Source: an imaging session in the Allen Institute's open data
# A familiar picture, a few degrees off: gaze decides which cells respond in mouse visual cortex

A mouse sees the same photograph flashed again and again. One neuron in its visual cortex responds to a few flashes and then falls silent, and another takes over. Nothing on the screen has changed. The eye has moved by about five degrees.

This handover runs through the whole session described here. The excitatory cells of upper visual cortex look unreliable, but with the eye in the right place the strongest of them respond to about four flashes in five of their preferred picture. Gaze decides which cells respond, and running sets how strongly. More surprisingly, after the first few minutes the pictures evoke the least activity when the eye is in its most usual position.

## The circuit and the experiment

Layer 2/3 of primary visual cortex (V1) combines visual input, arriving largely through layer 4, with local inhibition and signals about the animal's state. It sends the result to higher visual areas. Each excitatory cell looks at one patch of the retina, so an eye movement changes which part of a scene the cell receives.

The session followed 155 excitatory cells, 175 µm deep in V1, in a 16-week-old female mouse. The cells carried the calcium indicator GCaMP6f, and their activity is given as the percentage change in fluorescence (ΔF/F). The mouse had been trained to lick when a repeating picture changed, and had seen these eight pictures in 13 earlier sessions. This was her first passive session with them: the spout was withdrawn and no reward came.

For an hour, pictures appeared for 250 ms with 500 ms of grey between them. There were 4,618 flashes, 355 changes of picture and 183 omitted flashes. Five minutes of grey came before and after, and a short film ended the session.

Her head was fixed, but her legs and eyes were busy. She ran during 57% of flashes, typically at 37 cm/s, and stood still during 37%. She made about 600 saccades, the quick jumps of the eye, with a median size of 5.7°. Nine-tenths of the time, gaze stayed within a span of 9.5° horizontally and 3° vertically. These degrees rest on an assumed eye size and are approximate, although the saccades are close to the 6.7° average reported for head-fixed mice (King et al., 2023, eNeuro).

## A quarter of the cells respond clearly

Thirty-nine of the 155 cells responded consistently to at least one picture with a mean rise above 2% ΔF/F. These are the "driven" cells below. A threshold of 1% would admit 70. Of the 39, 29 responded to just one picture, and a cell's second-best picture typically evoked a quarter of the response to its best. Sparse, selective responses to familiar pictures are the known outcome of this training (Garrett et al., 2020, eLife).

Many of the quiet cells were able to respond. Thirty more passed the 2% mark within part of the eye's range. The film drove 62 cells repeatably, and 47 of those were not among the 39. Eight still pictures probably just miss the features that most cells need.

## Most driven cells have a window of gaze

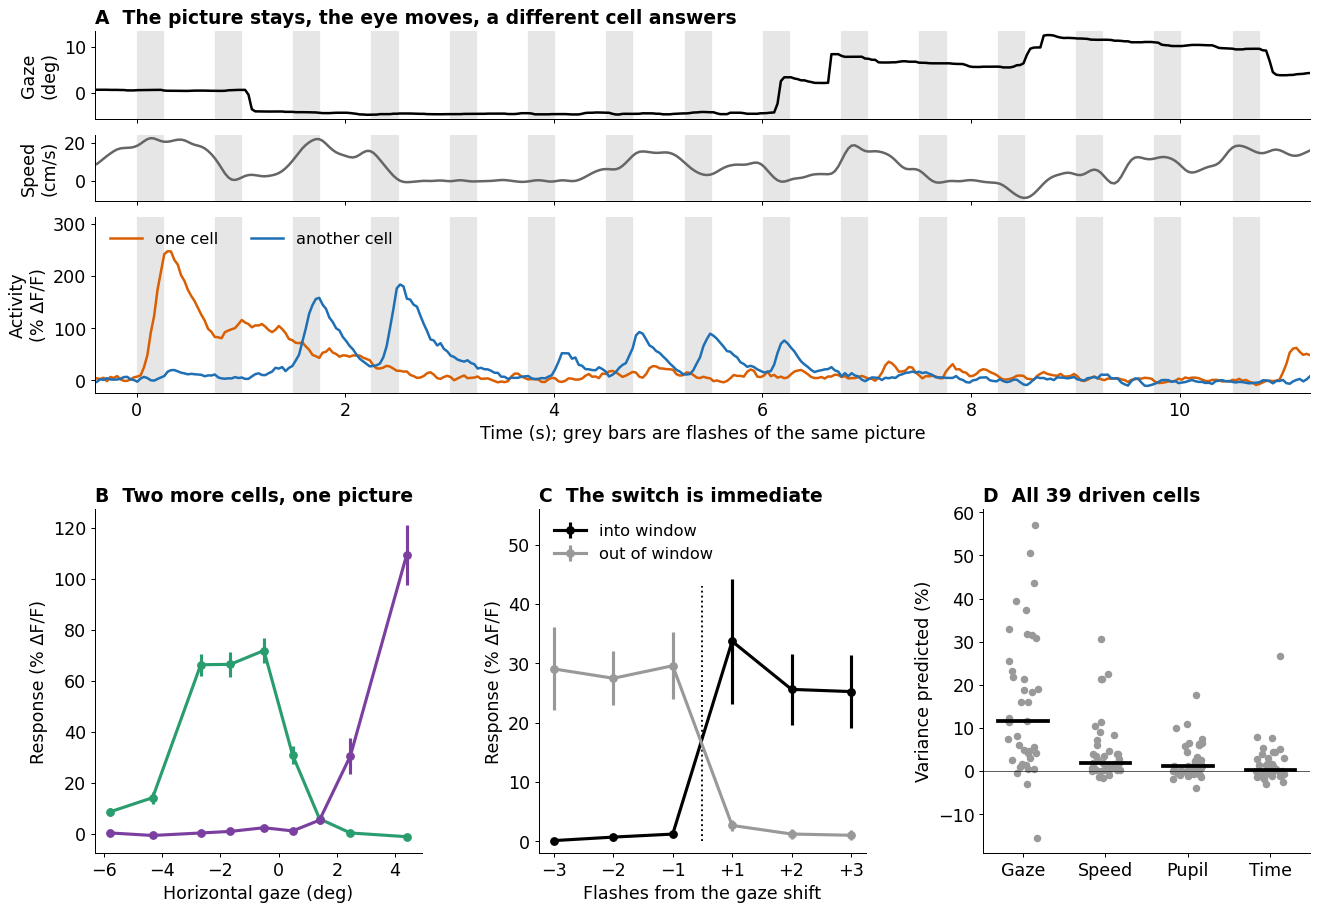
*A, two cells during one run of a single picture, chosen as a clear example. B, two other cells that prefer the same picture at different gaze positions. C, responses around gaze shifts into or out of a cell's window. D, how well each variable predicts single responses; bars are medians. Error bars are standard errors.*

In 35 of the 39 driven cells, the response to the preferred picture depended on horizontal eye position. Gaze predicted a median 12% of the flash-to-flash variance in held-out trials. Running speed predicted 2%, pupil size 1% and time in the session almost none. In the 14 strongest cells, gaze predicted 31% and speed 6%.

The dependence was steep enough to act as a window. Those 14 cells gave a detectable response to a median 28% of flashes of their preferred picture. With the eye inside the window the figure was 79%, though only about 45% at rest, and with the eye well outside it was 7%. In four well-defined cells the eye travelled past both edges, and their windows were only 3–5° wide at half height. Most other cells responded best towards one end of the eye's range, so their full width is unknown.

Saccades provided a natural experiment. When gaze jumped into a cell's window while the picture kept repeating, the mean response rose from 1% to 34% ΔF/F on the very next flash (33 cells, 49 shifts). When gaze jumped out, it fell from 30% to 3% (28 cells, 41 shifts). The switch worked in both directions of eye movement, and it was about as large when running speed barely changed.

Other explanations fit poorly. During fast running alone, gaze still predicted 30% of the variance in the strongest cells. It predicted 21% when the brain was steadiest under the microscope. It predicted nothing in those cells on a grey screen or for their least effective picture, so they do not simply report eye position. The effect was much weaker in the still mouse, at 5%, when responses were small.

The probable mechanism is retinal. A shift of the eye slides an edge onto or off the sensitive part of a cell's receptive field, and the spike threshold sharpens that change into a switch. If so, a cell's best gaze should differ between pictures. Nine cells were strongly gaze-dependent for more than one picture, and three of them had windows at least 6° apart. The other six kept the same position, so an additional signal about eye position cannot be excluded. Receptive fields were not mapped.

## Three degrees halves the similarity of the population pattern

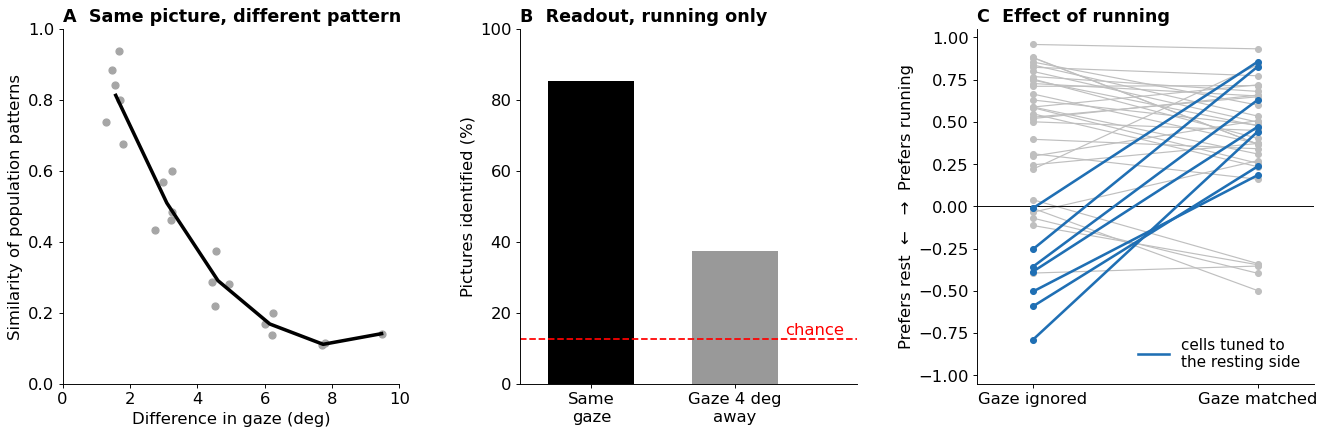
*A, similarity of the patterns evoked by the same picture at two gaze positions. B, identification of the picture from single flashes. C, the effect of running on each driven cell; blue cells have windows at the end of the range where the resting eye often sits.*

Because the cells have different windows, one picture evokes a family of patterns. On a scale where 1 means identical apart from noise, the patterns had a similarity of 0.81 for gaze positions 1.6° apart. This fell to 0.51 at about 3° and to 0.17 at about 6°, the size of one ordinary saccade.

A linear readout trained at one gaze position identified the picture on 85% of new flashes in the running mouse. With gaze about 4° away it managed 37%, against a chance level of 12.5%. The information was still present, since a readout trained across all positions reached 84% during running. A downstream area could therefore recognise the picture by pooling cells with different windows. This patch of layer 2/3 has done little of that pooling itself.

Gaze also creates part of what looks like shared noise. Cells that preferred the same picture and had similar windows fluctuated together from flash to flash, with a correlation of 0.28. Those with distant windows were slightly opposed, at −0.07. Allowing for gaze brought these values to 0.16 and 0.01, whereas allowing for speed and pupil size hardly moved them.

Distance in the cortex mattered much less. Across all cells, shared fluctuation was 0.02 for pairs 20–50 µm apart and 0.01 beyond 200 µm. Driven cells within 50 µm had somewhat similar picture preferences, with a correlation of 0.23 over only 40 pairs, and this vanished beyond 100 µm. Gaze windows formed no clear map. The cells that replace one another at a saccade are intermingled.

## Running triples the driven cells' responses, and gaze can hide it

Legs and eyes moved together. Of 179 starts of running, 85% came within 0.75 s of a saccade, against 22% of ordinary moments. Gaze usually moved the same way at a start, and on the whole it sat about 3° to one side of its median resting position during running.

At matched gaze, running multiplied the driven cells' response by 3.1 (95% interval 2.2–4.2), and 34 of the 39 cells gained. The gain stayed threefold at similar pupil sizes. It behaved like a step, because fast running added nothing over slow running. Across all 155 cells and all pictures, the response roughly doubled.

With gaze ignored, 12 cells appeared to prefer rest. Seven of them had windows at the resting end of the eye's range, and all seven responded more during running once gaze was matched. Running had been raising their gain while carrying the picture out of their window. The other five gave small responses, and four of them still favoured rest.

The start of movement was stronger than its continuation. When the mouse set off after at least 10 s of rest, mean activity across all cells rose from 0.35% to 1.6% ΔF/F, with a rise on 26 of 27 occasions. During sustained running it averaged only 0.5%. Such a start brings arousal, higher gain and a newly positioned picture all at once.

Running is well known to raise gain in V1. A common account has VIP interneurons releasing excitatory cells from inhibition, although the main inhibitory classes all become more active when a running mouse sees a stimulus (Pakan et al., 2016, eLife). This session measures the gain but cannot identify its source.

## The pictures evoke least where the eye usually points

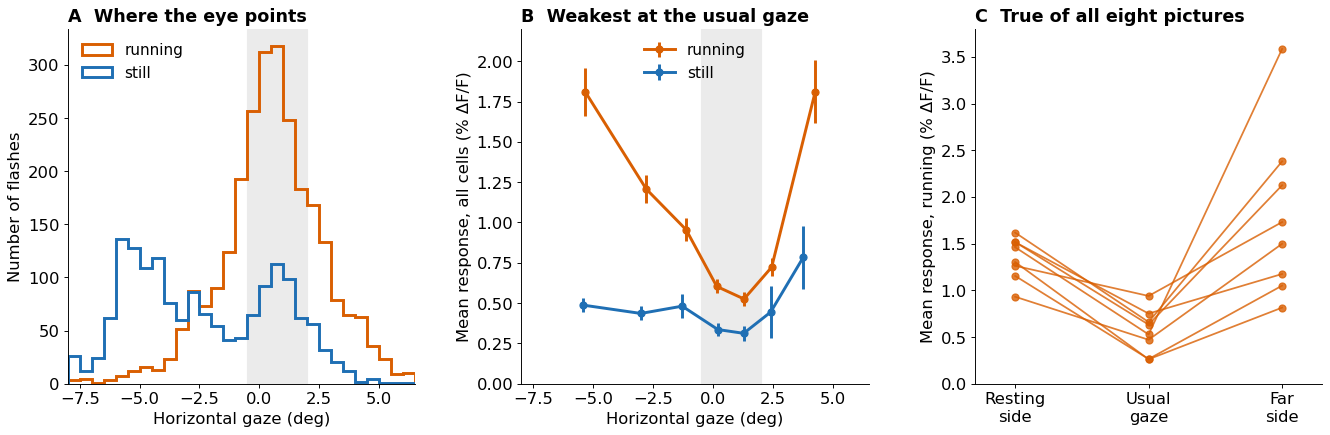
*A, gaze during running and rest; shading marks the usual running position. B, mean response of all 155 cells, with standard errors. C, the same comparison during running, one line per picture.*

If eye movements merely exchanged one set of cells for another, total activity should be about the same at every gaze position. Instead it had a deep trough. Half of all flashes during running arrived with the eye in a band 2.5° wide, and there the mean response of all cells was 0.57% ΔF/F. A few degrees towards the resting side it was 1.33%. A few degrees the other way it was 1.83%. The same pictures thus evoked 2.3 and 3.2 times as much activity when slightly displaced.

The trough appeared for all eight pictures, and about four cells in five were more active on each flank. It was also present in the neuropil, the mesh of axons and dendrites between the cells. On a grey screen there was no two-sided trough, and in the still mouse it was shallower.

Unusual gaze positions tend to follow saccades and bursts of arousal, and these explain part of the effect. But more than 4 s after a saccade, the flanks still gave about twice the central response, although that comparison rests on few fixations. Allowing for speed, pupil, recent saccades and the start of running left about three quarters of the excess. The trough was there on the first flash of a new picture too, so it does not need the immediately preceding repeats.

The trough may have formed largely that day. In the first five minutes, over a handful of fixations, the usual gaze gave 0.94% and the resting flank a similar 1.1%; the far flank was not visited. The response at the usual gaze then fell to 0.5–0.6%, while the flank stayed high. Allowing also for where the eye had been over the preceding seconds to minutes left only about half of the excess.

One guess is that repetition quietens the cells that a picture usually drives, so that a small shift reaches cells that have been spared. To them the old picture would be partly new. Learning over days could contribute. Familiar pictures evoke less activity than novel ones in these cells (Garrett et al., 2020), and familiarity with gratings can be specific to the trained eye and comes with more activity in somatostatin interneurons (Montgomery et al., 2022, Frontiers in Neural Circuits). But this session had no novel pictures for comparison. Adaptation within the hour should dig the same trough for novel pictures, whereas a lasting memory should produce it only for familiar ones, and from the first minute.

## Different cells mark the flash, its end and the gap

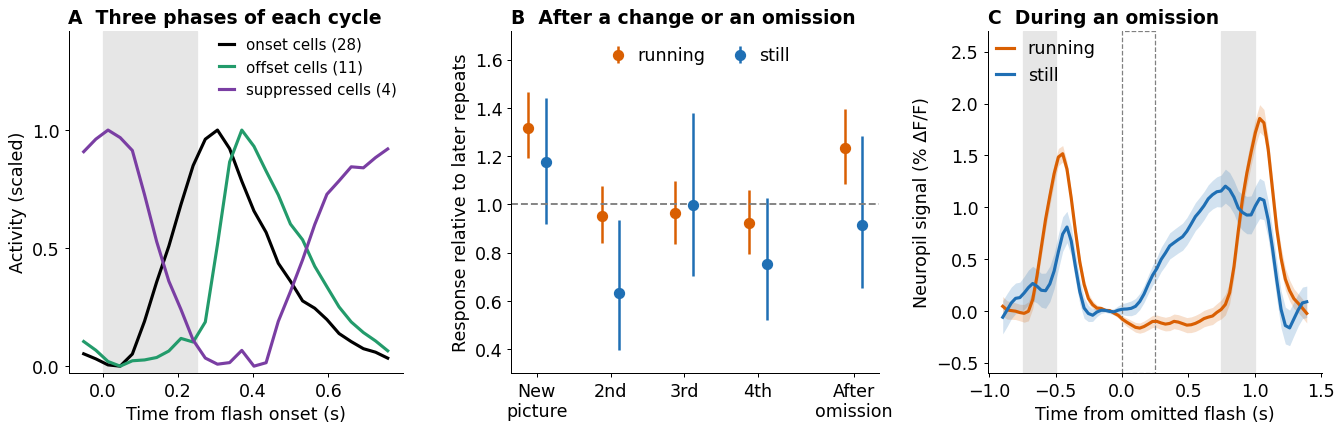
*A, time courses of three groups of cells; grey marks the picture. B, population response at matched picture and gaze, during running and rest, with 95% intervals. C, neuropil signal around an omitted flash (dashed outline), with standard errors.*

The driven cells fell into two timing groups. Twenty-eight rose while the picture was on, reaching half their peak at a median of 184 ms. Eleven did so at about 300 ms, some 50 ms after the picture had gone. Of the 39 cells, 38 kept their group in separate halves of the trials. Most of the late cells responded to just one picture, so they carry its identity into the grey interval. They probably respond to the local reversal of contrast when a particular feature disappears, though with only one flash duration a long fixed delay remains possible.

Four other cells were clearly suppressed, and unlike the driven cells they were unselective. Averaged over all pictures, their inferred firing during a flash fell to roughly 10–30% of its level in the gap. One was the most active cell in the field and supplied 21% of all inferred activity during the hour. Selective excitation alongside unselective suppression is what would be expected if inhibitory cells pool many differently tuned neighbours. Suppression is probably more widespread than four cells, because calcium imaging cannot show it in a cell that is already silent.

## The previous flash matters less than gaze or running

The first flash of a new picture evoked 28% more population activity than later repeats at the same gaze and speed (95% interval 15–43%), or about 50% more in inferred firing. The advantage was gone by the second flash, with no further decline. It was clear during running, at 32%, and uncertain at rest, at 18%, although the two did not differ reliably. Which picture had come before made no clear difference. No reward was available, so the boost does not depend on earning one.

In the running mouse, the flash after an omission was also enlarged, by about 24% (interval 9–40%). At rest no boost was detectable. These results fit an adaptation that is specific to the picture, builds in one flash and partly recovers in an extra 750 ms, although brief arousal after either event could contribute.

Only two cells rose reliably during omissions, and both belonged to the suppressed group. The neuropil, however, depended sharply on state. In the still mouse it climbed by 1.0% ΔF/F through the missing flash, about as much as a real picture evoked at rest, and it rose on 50 of 58 occasions. During 111 omissions in the running mouse it stayed flat. Cell bodies followed weakly at rest, at 0.24%, and their inferred firing did not differ reliably between the states.

The rise was a slow ramp. Electrical recordings in this task also found firing that ramps through omissions without a distinct response at the expected time, though in mice that mostly ran (Nitzan and Buzsáki, 2025, Science Advances). A plausible guess is that each flash interrupts the ongoing activity of resting cortex, and a longer gap lets it return. That would need no prediction of the missing picture.

## What this patch of cortex does

In this mouse, layer 2/3 signalled particular pictures at particular positions of the eye, probably because gaze sets where they fall on the retina. A change of picture added about a quarter to the population's response and running doubled it. Running tripled the driven cells' responses, and one saccade could turn a cell fully on or off. Eye movements accounted for about a third of the apparent noise in the strongest cells, and for much of the apparent suppression by running.

These numbers come from one field on one day, in a mouse that ran and shifted her gaze often. Eye movements were observed and never controlled. The evidence that gaze selects the responding cells is strong, because the switch is immediate and reversible. The idea that the cortex grows used to pictures at one retinal position, over minutes or days, still needs its own experiment.

